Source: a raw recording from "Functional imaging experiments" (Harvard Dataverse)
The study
Two-photon imaging of one mushroom body output neuron type (MBON03, MBON04 or MBON22) per fly in 27 tethered Drosophila on an air-supported ball, each in five 5-min trials: alone, before, during, after-1h, after-2h. Housing groups are inferred from file labels.

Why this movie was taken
One of many routine recordings, not chosen for its content. The adult female was single-housed and never given a second fly (inferred from "iso-alone"), so "during" here is only epoch 3 of 5, about 14 min after epoch 1 began; epoch 1 is the fly's control. MBON22 (MBON-calyx) neurites express GCaMP6s and tdTomato. One plane, three panels of the same field: top, GCaMP6s (green, calcium); middle, GCaMP6s dF/F, black (0 or less) to pale yellow (1 or more), F0 being each pixel's 20th percentile, dim pixels damped; bottom, tdTomato (magenta, calcium-insensitive). 300 frames, 1.00 s apart, 0 to 300.6 s, each averaging 8 raw frames; 0.386 µm/pixel; orientation unknown. No timed stimulus; walking not shown. Rigidly aligned on tdTomato, smoothed, edges filled by reflection. Focal drift, deformation and bleaching are uncorrected: changes shared with tdTomato may not be calcium. The authors excluded the first minute over concern about laser-scanning onset.

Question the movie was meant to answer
Does MBON22 calcium signal vary over five minutes in a fly kept alone, and if so, when and where?

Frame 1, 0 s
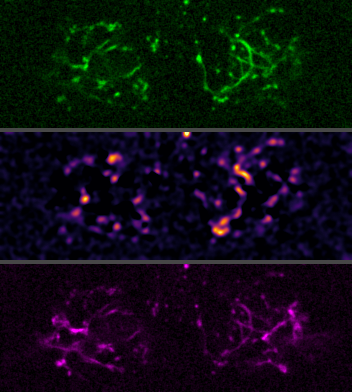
MBON22 is the output neuron that reads the mushroom body calyx. In other work it spreads its dendrites through the main calyx, the pedunculus and the lateral horn, and each neuron sends axon terminals to the crepine on both sides of the brain (PMC4273437). Synaptic drive and depolarisation let calcium into its neurites, where it brightens GCaMP6s; the indicator decays over about a second or more, so these one-second averages show slow changes, not spikes. With no timed stimulus, the recording probes spontaneous activity, possibly linked to unseen walking or internal state.

Two branched arbors, their centres roughly 65 µm apart, flank a sparsely labelled gap, probably the midline. They could be dendrites of the left and right neurons, but that spacing seems close for two calyces, and paired crepine terminals, with each neuron feeding both arbors, fit at least as well. A single plane cuts each tree into segments and spots, so isolated puncta need not be separate boutons. Many neurites on both sides start above their own low level for this movie, most strongly the curved branch and the bend near its medial end in one arbor. Some lateral branches rich in tdTomato show weaker GCaMP and little dF/F, which could reflect lower resting calcium, uneven expression of the two proteins, or a different set of neurites.

The widespread elevation may be a calcium response to laser onset, or later bleaching or focal drift lowering the baseline. One frame cannot separate these, so what tdTomato does next will matter.

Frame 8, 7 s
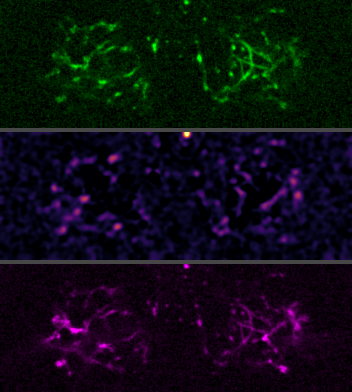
MBON22 shows no uniform activation here. GCaMP6s falls in some neurites while it rises in others, and the two sides behave alike. The curved branch and medial bend, strongest at the start, lose dF/F over the first two seconds while tdTomato looks largely steady, so calcium may be relaxing after laser onset. Early photobleaching or photoswitching of GCaMP6s alone could look similar.

From about 4 s, the tdTomato-rich lateral branches gain GCaMP6s signal, clearest in the oblique lateral branch of one arbor and also at the other's lateral edge. Their weak start was therefore not just uneven expression. Probably calcium rises locally there, perhaps from spontaneous calycal input, but a slight depth change could add to it.

The sharper loss between 6 and 7 s is less trustworthy: tdTomato changes too, with a long branch fading in one arbor and small puncta appearing near the midline in both channels, as expected if the focal plane shifted.

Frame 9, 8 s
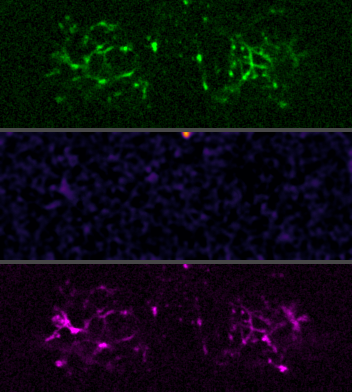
MBON22 loses nearly all its dF/F on both sides within one second, but most of this is probably tissue movement rather than neurons falling silent together. GCaMP6s usually decays over about a second or more, and tdTomato changes at the same moment. In one arbor the oblique lateral branch and medial bend fade in both channels, while in the other a thick lateral branch and a thin ring of neurites come into view. The brain has probably shifted in depth, perhaps as the fly moved.

The branches still in view remain bright in GCaMP6s yet sit near their own baseline, so this brightness is resting signal. The new plane may resemble much of the later recording, which would make earlier dF/F partly a depth difference and weakens my reading of the oblique branch's rise as calcium.

Some real calcium decline may remain at the lateral edges, where GCaMP6s is weak although tdTomato stays strong. The lone midline spot still elevated is cut by the field edge and is poor evidence of activity.

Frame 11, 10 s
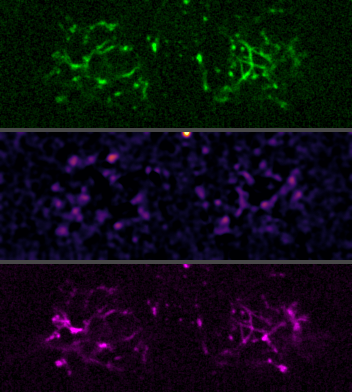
MBON22 regains a modest, patchy dF/F on both sides over these two seconds, but most of it probably reflects the brain easing part of the way back toward its earlier depth. The loss took one second; the return is slower, faint at 9 s and clearer at 10 s, and still well below the starting level.

In one arbor the oblique lateral branch and medial bend, which had faded in both channels, regain GCaMP6s, and the oblique branch also sharpens in tdTomato. A second strand now shows beside the central branches in both channels. In the other arbor the thin ring of neurites fades while a long lower branch emerges in tdTomato. Calcium alone could not rearrange the tdTomato label, so this supports the movement reading.

A small calcium rise could be hidden within it: the medial bend gains more GCaMP6s than tdTomato. However, the patchiness and the accompanying structural change give no clear evidence of a shared burst on both sides.

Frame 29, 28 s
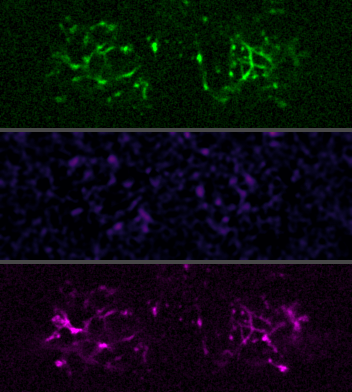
MBON22 settles close to its own low level on both sides by 28 s, with no sign of a large shared calcium burst. The patchy dF/F fades by about 16 s, partly recovers around 22 to 25 s, then weakens again. The midline spot at the field edge waxes and wanes in both channels over the same period, and at 26 s the leading curved and ring neurites of one arbor dip briefly in both channels, so small brain movements probably drive much of this patchiness.

The best candidate for calcium is a faint rise in the lateral branches of both arbors at 18 to 20 s, about 20% above their level at 15 s, where tdTomato stays within a few percent. The edge spot fluctuates through these seconds without settling at one level, so it does not account for the rise, though a small tilt remains possible. Because both sides take part, common input or a change of state could explain it. By 28 s the lateral branches have lost about 30% of their GCaMP6s while keeping strong tdTomato, and the central branches stay bright. This favours some real lateral calcium decline, though GCaMP-specific bleaching could contribute.

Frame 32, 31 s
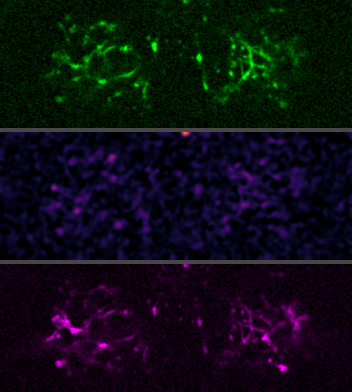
MBON22 stays near its own low level, with a small rise at the end. dF/F dips slightly at 29 s, returns in a few puncta at 30 s, and by 31 s is a little higher in lateral and central branches of both arbors. tdTomato stays steady in the lateral branches, so a small calcium rise shared by both sides is possible, perhaps from background calycal input or a change of state. Two seconds of weak signal cannot establish it, especially as dF/F also lifts slightly between the arbors.

Movement still competes with this reading. The midline edge spot jumps at 30 s and remains high at 31 s, while the upper arc of one arbor becomes more continuous in both channels, as a slight shift or tilt of the brain would produce. The edge spot's jump, far larger than any change in the arbors, is not evidence of a calcium burst.

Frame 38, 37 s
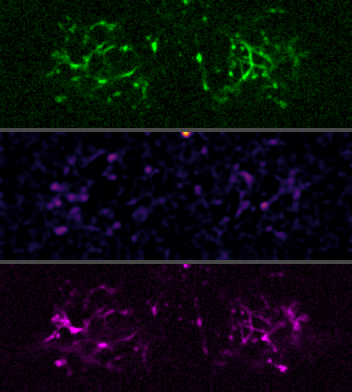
MBON22 holds a weak elevation that becomes confined to its neurites, without building into a burst. Until about 33 s, a faint dF/F haze also covers the unlabelled gap between the arbors, so part of the rise I noted at 31 s was background rather than neuronal calcium. The haze clears from 34 s, leaving modest dF/F in the lateral branches of both arbors and in a curved central branch and the oblique lateral branch of one.

The lateral tdTomato stays nearly steady while GCaMP6s remains slightly raised there for several seconds, which makes a small, shared calcium rise somewhat more plausible. Weak background calycal input or a change of internal state could sustain it. However, the midline edge spot stays high throughout, and the other arbor's upper arc becomes less continuous in tdTomato, so a slight tilt or depth change could still produce this pattern. The central branches' bright GCaMP6s remains mostly resting signal.

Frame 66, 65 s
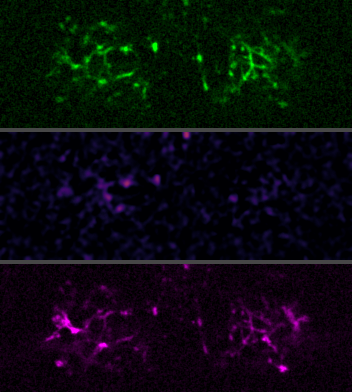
MBON22 shows its best candidate so far for a real calcium event: a lateral rise shared by both arbors that steps up at 38 s and peaks around 40 to 41 s. GCaMP6s in the tdTomato-rich lateral branches then stands about 70 to 85% above its level at 29 s, while tdTomato there changes by only a few percent. The outlying puncta join in. The signal is still high at 46 s and has lost most of its height by 51 s, then stays weakly raised on both sides until about 64 s. Common input or a change of state could drive both sides, and this falls within the minute the authors excluded.

The brain is unusually still during the peak, since the midline edge spot is steady from about 34 to 48 s. From 50 s it jumps from one second to the next, in both channels and roughly ten times as much, so fast rocking starts as the lateral signal is fading. A change in the fly's behaviour could probably link the two, though behaviour is not shown.

By 65 s the visible dF/F also lies in the central and medial branches of one arbor. A connecting strand there becomes clearer in both channels while fine branches opposite weaken in tdTomato, so this later, one-sided pattern is probably mostly a depth shift.

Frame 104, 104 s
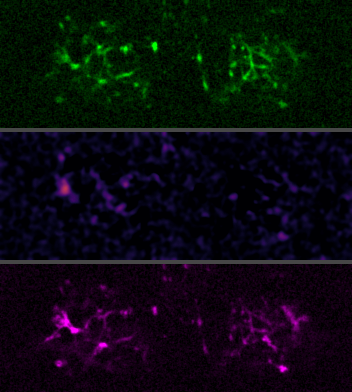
MBON22 lets its lateral signal sink on both sides to its lowest level so far, around 88 to 100 s, and then raises it abruptly on both sides at 102 s. Lateral tdTomato slips by only a few percent during the slow fall, so calcium entry probably eases, with some depth drift or bleaching mixed in. Between 101 and 104 s lateral GCaMP6s climbs by nearly half in the leading arbor and by about a third opposite. Lateral tdTomato rises slightly on one side and falls on the other, so it cannot explain a gain on both. The dF/F makes this look lopsided because the thick lateral branch of the leading arbor stands out, with only a weak outlying punctum opposite. This recalls the shared lateral event around 40 s, and input to MBON22 or a change of state could drive it.

The central strand and medial spots of the leading arbor behave differently. They rise and fade repeatedly in the same layout, and their tdTomato rises and falls with them. The midline edge spot keeps jumping from second to second for much of the interval. The brain rocking in depth probably explains most of this central pattern, although weak local calcium fluctuations could be mixed in.

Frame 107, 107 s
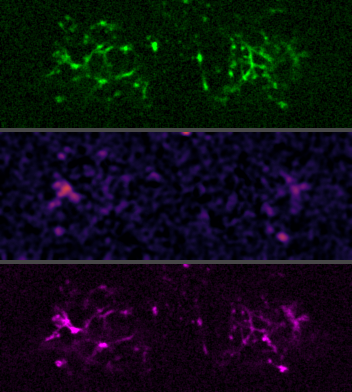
MBON22's lateral rise persists for all four seconds and grows on both sides. In the leading arbor the thick lateral branch keeps climbing, and by 107 s the rise includes its short side branch and the outlying punctum. The opposite lateral branch and its outlying punctum strengthen through 106 and 107 s and nearly catch up. Lateral tdTomato stays almost level in the leading arbor and regains only part of its earlier loss opposite, favouring a real calcium rise like that around 40 s, but now outside the excluded first minute. Shared input or a change of state could drive both sides; the apparent lag on one side may be only a detection difference.

Meanwhile the leading arbor's central strand gains little, so the labelled neurites do not all rise together. Some caution remains: from 106 s a faint haze lifts dF/F even in unlabelled tissue, and the midline edge spot jumps in both channels, so background and a slight tilt probably add to the later increase.

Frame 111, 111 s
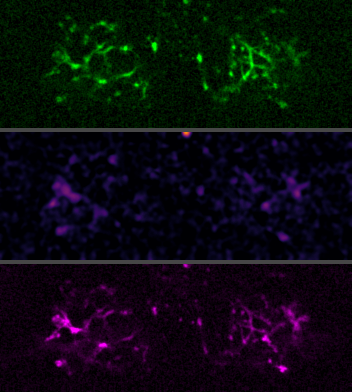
MBON22 holds its lateral rise on both sides through these four seconds, at or close to the level reached at 107 s. The opposite lateral branch hardly changes. The leading arbor's thick branch slips by less than a tenth, mostly in the last second, and part of that slip is shared with tdTomato, so it is not yet a calcium decline. The background haze clears by 110 to 111 s without taking the lateral signal with it, which shows that the haze was not its source. An elevation lasting this long suggests sustained or repeated calcium entry rather than one brief input blurred by GCaMP6s.

The brain also shifts slowly here. The midline edge spot climbs smoothly instead of flickering. At 111 s the leading arbor's ring looks more complete in GCaMP6s and a fine connecting strand opposite clears in tdTomato. This drift followed the onset of the lateral rise by several seconds, so it did not start it, but a behavioural change could accompany both.

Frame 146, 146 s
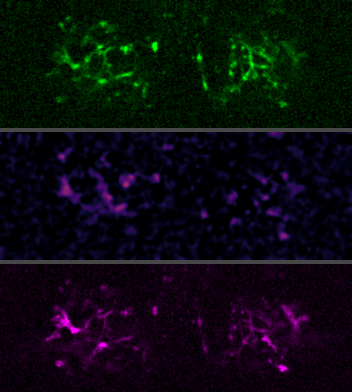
MBON22 drives its lateral branches to two peaks in this interval, on both sides together. The first and strongest comes at 113 to 114 s, when lateral GCaMP6s stands roughly twice as high as in the quiet seconds before 102 s. It eases to a partial dip around 127 to 131 s, then peaks again at 137 to 140 s, only slightly lower, and is falling once more by 146 s. Side branches and outlying puncta follow the same course, while lateral tdTomato changes by only a few percent. Sustained but fluctuating calcium entry, perhaps from varying calycal input or a lasting change of state, is plausible. The midline edge spot peaks near 112 s but is no higher than average during the second peak, which weakens tilt as the sole explanation.

The central and medial elevation of the leading arbor looks different. It stands out at 123 s and again at 146 s, when a central connecting strand is clear in both channels and the opposite lateral branch weakens slightly in tdTomato. The medial spots brighten in tdTomato along with GCaMP6s, so this is probably mostly recurrent brain movement, with at most a small calcium rise in the ring of neurites.

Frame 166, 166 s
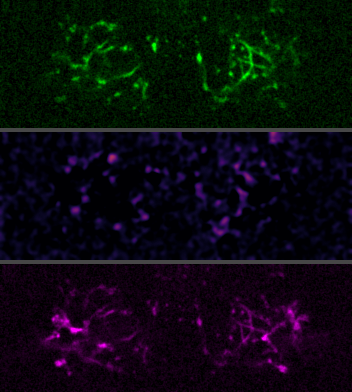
MBON22 lets its lateral signal drain away over some 20 s, and is then carried into a different plane by 166 s. In the leading arbor the thick lateral branch weakens unevenly from 146 s, and by 163 s it is close to the level it had before the rise at 102 s; the opposite lateral branch falls with it. Lateral tdTomato slips only slightly, so calcium entry probably tapers off on both sides as input to MBON22 or a state change eases. The final step to 163 s is partly a brief dip, since background dF/F falls too and the leading branch recovers a little one second later.

The central strand and medial spots of the leading arbor stay raised while the lateral branch declines. The medial spots are just as raised in tdTomato, which points to depth; the ring of neurites carries a little extra GCaMP6s that has gone by 163 s, so a small calcium component there is possible.

The 166 s pattern is mostly structural: tdTomato shows the leading arbor's thick lateral branch broken up, its upper arc emerging and crossing branches appearing opposite. The new dF/F along the opposite arbor's medial, curved neurites is thus weak evidence of calcium entry.

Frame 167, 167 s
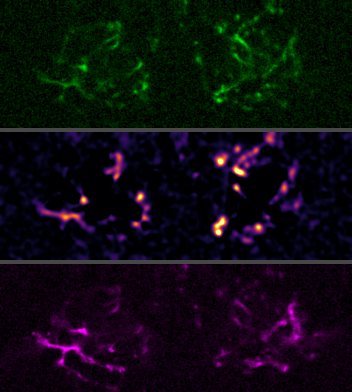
The brain probably makes a large, abrupt move in depth here, carrying different MBON22 neurites into the plane on both sides within one second. The dF/F is far stronger than in the preceding frames, but tdTomato is rearranged at the same moment. In the leading arbor, a long, forked lateral branch appears; opposite, the crossing central branches and the curved strand toward the midline vanish, leaving the oblique and outer lateral branches. Calcium entry could not redraw the tdTomato label.

GCaMP6s itself does not brighten overall, and several central branches and midline puncta dim. The high dF/F therefore mostly marks neurites newly occupying places that are usually darker. An unseen body movement could cause such a jump, and calcium might rise alongside it, but this frame cannot isolate that.

The opposite arbor's curved branch and medial bend, prominent in the opening seconds, stand out again, so depth may have contributed more to that early elevation than laser onset.

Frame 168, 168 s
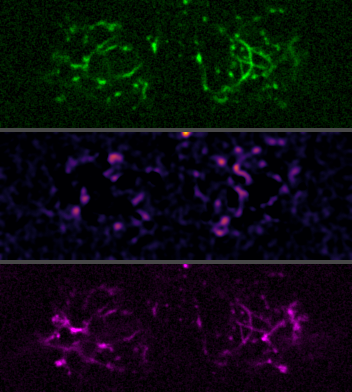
The brain springs most of the way back in depth within one second, so the jump at 167 s was a brief excursion and not a lasting shift. In the opposite arbor, the crossing central branches and the curved strand toward the midline return in both channels. The leading arbor loses its long, forked lateral branch and again shows broken-up lateral pieces and an upper arc, much like the layout at 166 s. A quick body movement, such as a postural adjustment or a proboscis movement, could probably do this, but behaviour is not shown.

MBON22 loses most of its dF/F with this return, while its central branches look brighter in GCaMP6s. That brightness is therefore mostly resting signal, and the fall is not evidence of neurons falling silent. Modest dF/F remains along the opposite arbor's medial curve and bend, but the edge spot is high again and the plane still differs from 163 s, so residual displacement explains it at least as well as calcium entry.

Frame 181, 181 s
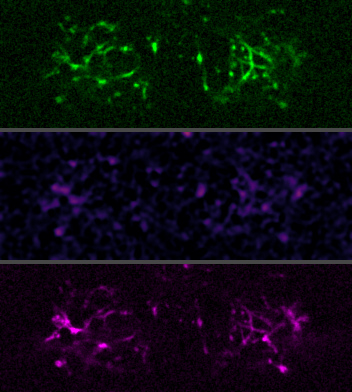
The brain settles only slowly after its jump, and MBON22 raises a small lateral signal as it does so. By 172 s the dF/F of the central and medial neurites has sunk further, then it partly returns at 175 to 179 s along much the same neurites as at 168 s, including the opposite arbor's medial curve. tdTomato departs from its usual layout again in these seconds, so this waxing is better explained by displacement than by calcium entry.

The lateral branches behave differently. In the opposite arbor their GCaMP6s climbs from about 169 to 174 s while tdTomato there stays level; the leading arbor also gains, but partly because its lateral tdTomato is recovering. At 181 s both sides rise further, with their outlying puncta, by about a quarter in the leading arbor and a sixth opposite. Lateral tdTomato gains about a tenth in the leading arbor and slips slightly opposite, so return toward the earlier plane accounts for only part of this. A small, shared calcium rise from common input or a change of state is the likelier source of the rest.

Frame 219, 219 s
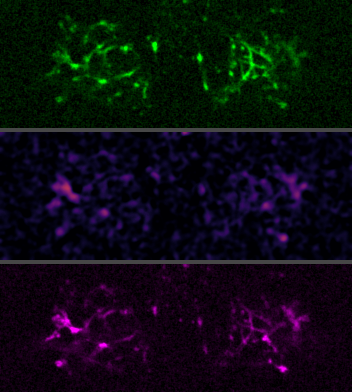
MBON22 lets its lateral calcium signal subside on both sides, then raises it again quickly. The modest elevation seen at 181 s lasts until about 188 s and has mostly gone a second later. Both arbors then stay low until 206 s. Between about 207 and 210 s the lateral branches and outlying puncta brighten by some 50% on both sides, and they hold that level through 219 s. A rise of this speed followed by a plateau suggests that calcium entry switches on and is then sustained.

Lateral tdTomato changes by only a few percent, so depth alone cannot easily explain the rise. Yet movement is not absent: the midline edge spot stops flickering at about 203 s and climbs smoothly until 212 s, so the brain shifts slowly as the rise begins. Afterwards the spot drops and flickers again while the branches stay high, which separates the two. A change in the fly's behaviour or state could produce both the shift and the calcium entry, but behaviour is not shown. The leading arbor's central strand is dark at 213 s and only faint at 219 s, so the rise is not shared by all labelled neurites.

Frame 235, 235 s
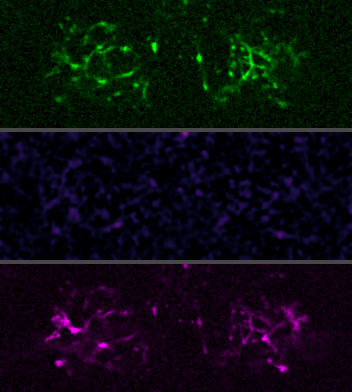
MBON22 lets its lateral calcium signal taper on both sides, this time with little structural change to confuse the reading. The thick lateral branch of the leading arbor and the opposite lateral branch stay high until about 222 s, then fall unevenly through 227 s and have lost most of their elevation by 231 to 235 s, with a little still remaining. The outlying puncta fade too, and one punctum in the opposite arbor is still raised at 227 s. The fall takes more than 10 s, longer than GCaMP6s decay alone should need, so calcium entry probably eases gradually as shared input or a state change wanes.

Lateral tdTomato stays strong and steady. The midline edge spot swings up and down from one second to the next throughout the fall, so rocking of the brain does not trace its smooth course. A midline strand sharpens slightly in tdTomato by 235 s, so a small depth shift may contribute. The central branches stay bright at low dF/F, consistent with resting signal. The rise from quiet at 206 s and this return make progressive bleaching alone an unlikely cause.

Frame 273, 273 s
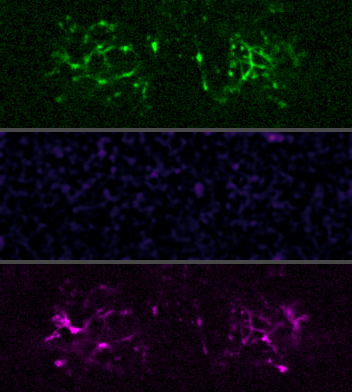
MBON22 stays quiet on both sides from about 240 to 273 s, one of the longest calm stretches so far. The last of the lateral signal drains away by about 241 s, and after that both sides show only small, short bumps. Lateral GCaMP6s in both arbors is lower while tdTomato there stays strong, so calcium probably remains low after the earlier rise ended. Slow GCaMP-specific bleaching could add to this, and these frames probably help set the baseline, so low dF/F does not mean absent calcium.

The brain keeps rocking while the neurites are quiet. The midline edge spot flickers strongly in both channels, often from one second to the next, yet the lateral branches do not follow. That dissociation strengthens the case that the earlier shared lateral rises were not simply this movement. At 249 s and again at 257 s the leading arbor dims in both channels for about a second, and at 257 s weak dF/F appears along the opposite arbor's curved medial neurites, so these are probably brief depth excursions like a small version of the jump at 167 s. A midline punctum and a new edge patch at 273 s are too isolated to count as a burst.

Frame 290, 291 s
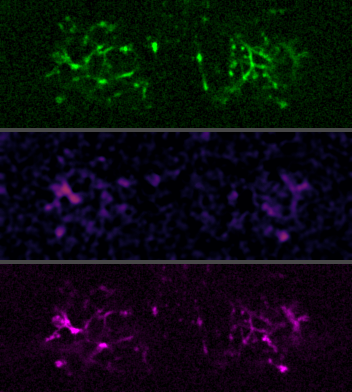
MBON22 ends its quiet stretch with a weak, movement-mixed rise and then a clear lateral event on both sides. At 276 to 279 s dF/F lifts along the leading arbor's central ring and medial spots, with only a weak counterpart opposite, and it is nearly gone by 281 s. The medial spots brighten as much in tdTomato as in GCaMP6s, so this is mostly a depth shift. The ring and the thick lateral branch gain somewhat more GCaMP6s than tdTomato, so a small, brief calcium rise may be mixed in.

The second rise is better supported. From about 283 to 286 s the lateral branches climb by roughly half on both sides and stay there through 291 s, joined by both outlying puncta, while lateral tdTomato changes by only a few percent. The midline edge spot climbs at 286 to 288 s, after the rise has begun, and has fallen by 291 s with the branches still high, so its movement does not track this event. Shared input or a state change probably drives it, and its return this late argues against simple bleaching. Slight fragmentation of a midline strand in tdTomato still suggests a small depth shift.

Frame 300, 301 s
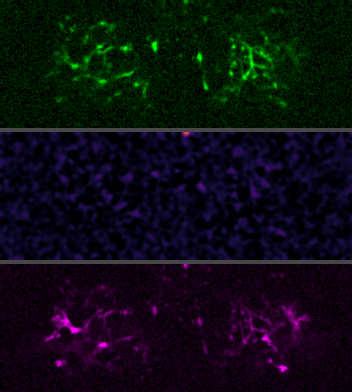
MBON22 ends its last lateral calcium event on both sides in two stages, faster overall than the taper that began around 222 s. In the leading arbor, the thick lateral branch, its side branch and the outlying punctum stay elevated through 294 s. Lateral GCaMP6s then loses about a third to two fifths of its elevation within one second on both sides, pauses until 297 s, and falls again to near baseline by about 300 to 301 s. The opening step is close to GCaMP6s decay, so part of the calcium entry probably stopped abruptly, while the pause suggests that some input continued for a few seconds. This is too quick for gradual bleaching.

Lateral tdTomato stays strong and steady. The edge spot stays high only from 297 s, after the first step, so its movement does not explain that step. Faint central dF/F lasts until 298 to 299 s, too weak to interpret.

Across the recording, the best-supported variation is therefore recurrent, laterally weighted and bilateral, lasting seconds to tens of seconds; its cause remains unknown without behaviour.

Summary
MBON22 reads the mushroom body calyx. In other work its dendrites lie in the calyx, pedunculus and lateral horn, and each neuron's axon terminals reach the crepine on both sides (PMC4273437). The two arbors here could therefore be left and right dendrites, or paired terminals fed by the same neurons. GCaMP6s reports calcium over seconds, while tdTomato reveals movement.

The widespread elevation in the first seconds, its collapse at 8 s and the jump at 167 s were mostly brain movement in depth, because tdTomato was rearranged too. With the tissue steadier, tdTomato-rich lateral branches on both sides rose together from 30 s, peaking at 40 to 41 s, and sank to a low around 88 to 100 s. They rose again at 102 s, peaked at 113 to 114 s and at 137 to 140 s, and drained away by about 163 s. A weaker rise at 180 to 188 s was partly mixed with movement. Another switched on at 207 to 210 s, held to 222 s and tapered until about 240 s. The branches then stayed quiet to 273 s, and a weak central rise at 276 to 279 s was mostly movement. The last lateral event began at 283 s and was gone by 301 s.

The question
Yes, with caution. MBON22-labelled neurites very probably vary in calcium in this lone fly, as recurrent rises lasting seconds to tens of seconds, strongest in the lateral branches and shared by both sides. During the events after the first minute lateral GCaMP6s was about 70% above its quiet level, while tdTomato there differed by about 4%. The 40 s event is similar but falls in the excluded minute. The 0 to 8 and 166 to 168 s changes do not count. Movement is not wholly separate: slow shifts of the midline edge spot correlate moderately with the lateral signal (about 0.5), and this spot climbs smoothly near some onsets. It also flickers while the branches stay quiet or high, so it does not explain them. Single-plane imaging and one fly limit confidence, and the cause is unknown without behaviour.

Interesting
First, the labelled neurites fall into two sets. Lateral branches and outlying puncta have a GCaMP6s to tdTomato ratio roughly a quarter of that in the central network, and they fluctuate while the central network changes by under a tenth. The same split appears in three other recordings of this fly. They may be compartments of MBON22, such as different parts of its arbor, or they may belong to different cell types labelled by the driver. Confidence in the split is high, in its cause low. Single-cell labelling and volumetric imaging would decide.

Second, the two sides rise and fall together almost perfectly (correlation about 0.97 for lateral GCaMP6s, 0.09 for tdTomato, after the first minute). Bilateral axons of one neuron, common input, or a brain-wide state could explain this; in other work walking raises activity across much of the fly brain (PMC10168698, PMC6395010). Confidence is high for synchrony and low for cause. Recording walking, and labelling or silencing the neuron on one side only, would separate these.

Third, the lateral signal took well over 10 s to fade after 222 s, but after 294 s it dropped partly within one second and was gone about 6 s later. Input may taper in one case and stop in steps in the other, or clearance may vary. Confidence is low, with so few events. Faster imaging of many events, alongside voltage recording, would show whether drive or clearance sets the decay.

